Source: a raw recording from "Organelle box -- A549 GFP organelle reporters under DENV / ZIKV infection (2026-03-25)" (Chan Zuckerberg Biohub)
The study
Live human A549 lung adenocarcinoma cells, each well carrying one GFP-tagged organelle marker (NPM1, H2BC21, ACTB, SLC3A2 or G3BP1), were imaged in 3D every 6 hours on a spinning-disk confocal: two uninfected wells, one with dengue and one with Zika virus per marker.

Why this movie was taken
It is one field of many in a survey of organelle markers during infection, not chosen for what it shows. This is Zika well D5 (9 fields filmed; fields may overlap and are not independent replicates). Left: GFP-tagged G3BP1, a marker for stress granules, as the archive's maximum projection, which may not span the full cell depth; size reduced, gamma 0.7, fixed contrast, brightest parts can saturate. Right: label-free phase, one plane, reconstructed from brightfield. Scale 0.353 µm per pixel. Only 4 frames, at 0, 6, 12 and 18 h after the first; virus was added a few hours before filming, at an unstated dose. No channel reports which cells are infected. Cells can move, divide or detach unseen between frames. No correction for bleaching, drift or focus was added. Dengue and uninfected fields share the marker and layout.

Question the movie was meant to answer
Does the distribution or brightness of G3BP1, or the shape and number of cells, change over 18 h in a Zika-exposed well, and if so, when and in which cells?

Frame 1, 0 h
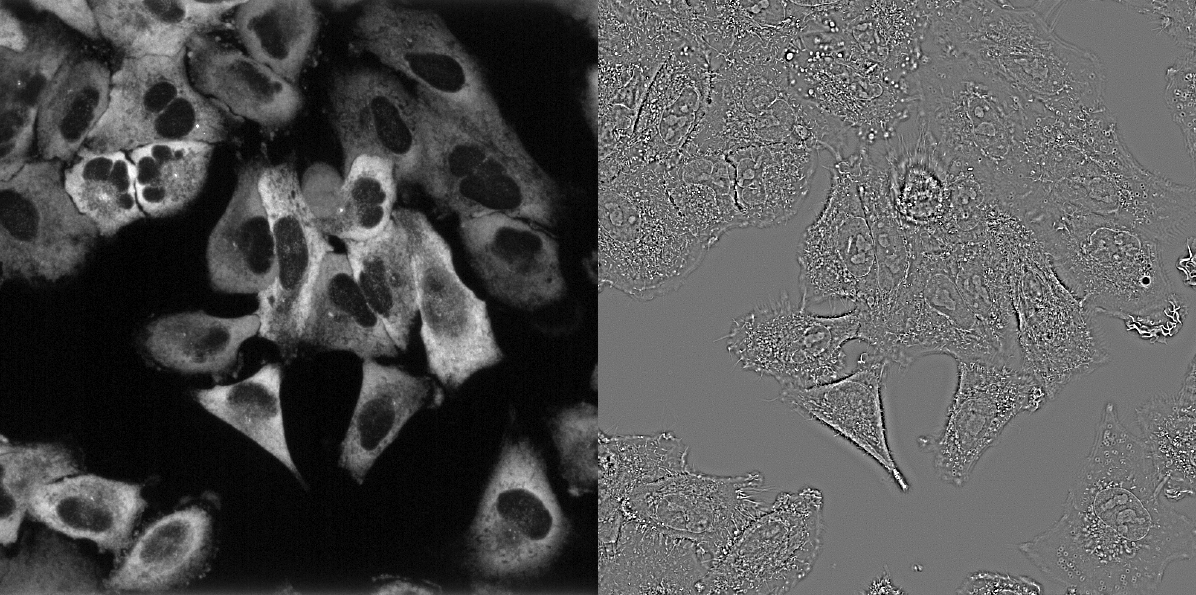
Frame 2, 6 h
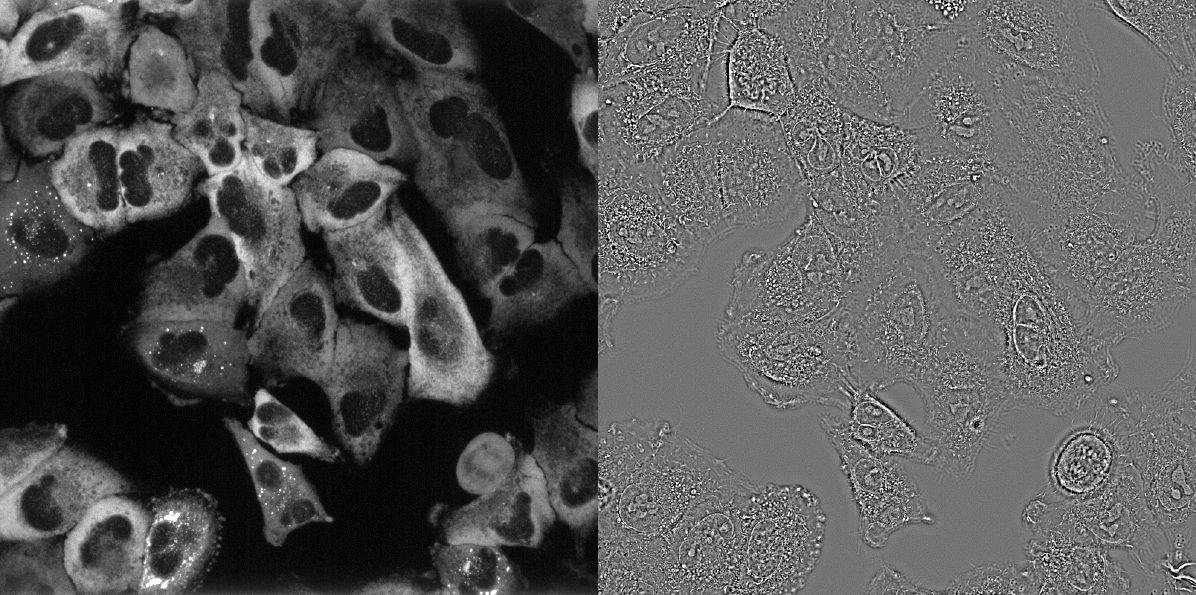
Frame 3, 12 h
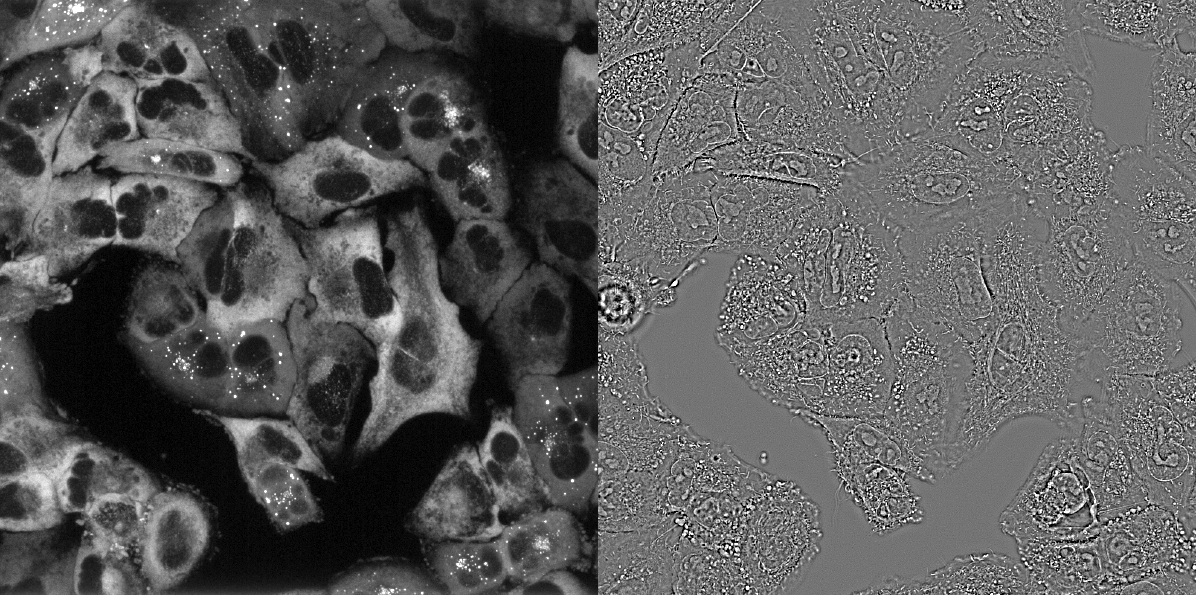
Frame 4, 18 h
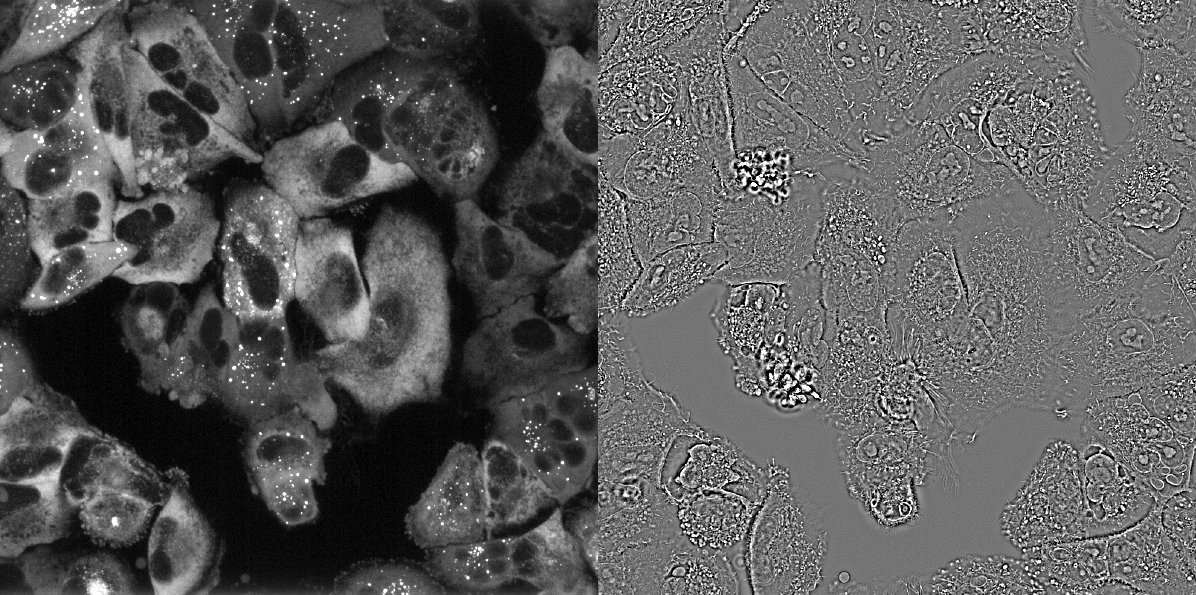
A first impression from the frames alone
A bright G3BP1 cluster fades as the cell area becomes riddled with dark compartments. Frames: at 12 h this area holds bright tight clusters beside lobed nuclei. At 18 h it holds a broad cell with many small G3BP1-free compartments, a dimmer mottled centre and strong ringed texture in phase. Knowledge: Zika can drive ER-derived vacuolation in other cells. Inference: clusters may loosen or dissolve as the cell enters a vacuolated or nuclear-fragmenting state, giving an ordered sequence of condensation then compartment swelling. Cell identity between frames is likely but not proven.

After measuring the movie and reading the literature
Lobed-nucleus cell rounds up; granule cluster dims
In one Zika-exposed cell, one of two bright stress-granule-protein clusters beside already lobed nuclei dimmed strongly over six hours as the dark compartments became smaller and more numerous, but clusters in 14 other cells kept about the same signal overall, so this is a single-cell event and not a shown sequence.

First, what could not be tested. Telling nuclear lobes from vacuoles needs DNA and ER markers; ordering needs short intervals; volume needs the z-stack; infection needs a viral marker. None is in these files.

What is seen. In one cell at upper right, two groups of large lobes each cup a G3BP1 cluster at 12 h; at 18 h the cell is rounder, with a mottled centre and a fan of small dark compartments. One of its two clusters fades beyond the comparison range (0.41 of its excess, against 0.71-1.71, median 0.99, in 14 other cells of three Zika fields). The other falls to 0.71, equal to the lowest comparison. Dark objects rise by 7 in each of two overlapping windows, against -2 to +5 in those 14 cells and -3 to +1 in 7 uninfected lobed cells. So the compartment change is unusual and not just common lobulation.

The proposed sequence, condensation then compartment swelling with cluster dissolution, is not supported. The combination occurs in 1 cell and 0 of 14 others. Large lobes already existed while the clusters were bright, so the order is not shown. In the 14, more compartments do not go with more fading (correlation +0.31; cell c went from 7 to 12 objects while its cluster gained signal). Three of 14 clusters loosened, so looser clusters are not special to this cell. The 14 were chosen as recognisable at both times, which favours persistence, and the excess measure can be fooled by bright cell edges.

Swelling itself is undecided. Total dark area fell from 482-632 to 130-337 µm², but the upper window's dark level rose relative to cytoplasm (0.21 to 0.45), as overlying cytoplasm in a maximum projection would cause. Projection, rounding or focus could thus produce part of both the fall and the dimming. Bleaching is unlikely, since other clusters hold their signal.

Best reading, inferred: nuclear lobes or micronuclei in a rounding or deteriorating multinucleate cell. They are as dark as nuclei and the upper 12 h lobes have nuclear-type phase outlines. But some 18 h compartments look smooth, so vacuoles, alone or mixed with nuclear fragments, remain possible.

The nearest opened paper, PMC10830107, reports G3BP1 granules in about 10% of Zika-infected A549 cells. Gathering of Zika replication vesicles at the MTOC, vacuolation and micronuclei are also published. What is left is one live cell in which dimming and compartment multiplication coincide; cause and infection are untested. The record has no paper.

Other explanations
1. ER-derived vacuolation with real cluster dissolution (about 0.15). For: Zika vacuolation is published in other cell types; new small compartments; ringed phase. Against: large lobes pre-exist; no comparison cell does it. The fall in dark area is weak evidence against, because projection can fill dark areas.
2. Mixture: nuclear fragments plus vacuoles in a dying cell (about 0.15). For: unusual compartment number; ZIKV_2 at 18 h, x 140-240, y 0-70, has smooth strongly outlined dark compartments around a bright dome, without granules. Against: compartment identity unresolved.
3. Different or overlapping cell at 18 h (about 0.07). For: 6 h gap, mottled overlapped-looking patch. Against: same position and left neighbour, lower cluster still close by.
4. Focus, projection or display alone (about 0.03). Against: the compartments are also seen in phase, and comparison clusters keep a median 0.99 of their excess. Projection as a contributor is likely in the upper half.

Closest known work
Nearest opened: PMC10830107 (passages): A549, fixed; 10% of ZIKV-infected cells contain G3BP1 stress granules at 24 h. Same cell line, virus and marker; no live fate or nuclear fragmentation in the passages read.
PMC13288479 (opened, passages): WNV and ZIKV in A549 gather replication vesicles and ER at the MTOC in an aggresome with a vimentin cage; G3BP1 granules shown for WNV. Similar juxtanuclear position; no cluster dissolution in passages read.
PMC6613768 (opened, passages): stress-granule proteins redistribute and several colocalise with Zika replication sites.
PMC10754076 (opened, passages): live Zika ER replication compartments converge by the nucleus; no G3BP match.
PMC7508361 (opened, passages): Zika vacuolation and nuclear alterations in myoblasts, EM at 48 h; cites Monel et al. 2017 (not opened).
PMC5180086 (opened, passages): Zika raises micronuclei and multipolar mitoses in neural progenitors.
PMC13517270 and PMC10766649: word search for nuclear-shape terms only, no matches. PMC9555206: search abstract only.
Left as new: only a live view of one cell in which G3BP1 dimming and compartment multiplication coincide.

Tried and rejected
Correction: a first draft gave the comparison median as about 0.95; computed, it is 0.99. It also used falling dark area as a refutation of swelling; the rise in p10/p70 in the upper window shows projection filling could cause that, so the claim is withdrawn.
Measurements against a clean negative: cell c went from 7 to 12 dark objects (excess 1.26), cell o 3 to 6, cell b 4 to 6 with excess 0.89; clusters loosened (radius of gyration ratio above 1.1) in 3 of 14. Across the 14, excess ratio and change in object count correlate at +0.31, the opposite sign to the proposed link (n small).
The excess measure is contaminated by bright cell edges: uninfected cell U2b scored 147 to 50 with no visible cluster.
Automatic small-compartment counts per field did not separate conditions cleanly and traced borders; not used. Stricter spot counts at 18 h (Zika 437, 359, 463; dengue 110; uninfected 32, 60) still include edges; supporting only.
The 14 cells were chosen by eye as recognisable at both times, which favours persistence. ZIKV_0, DENV_0 and uninfected1_7 were not opened (limit of five). SLC3A2 and H2BC21 fields were not available.

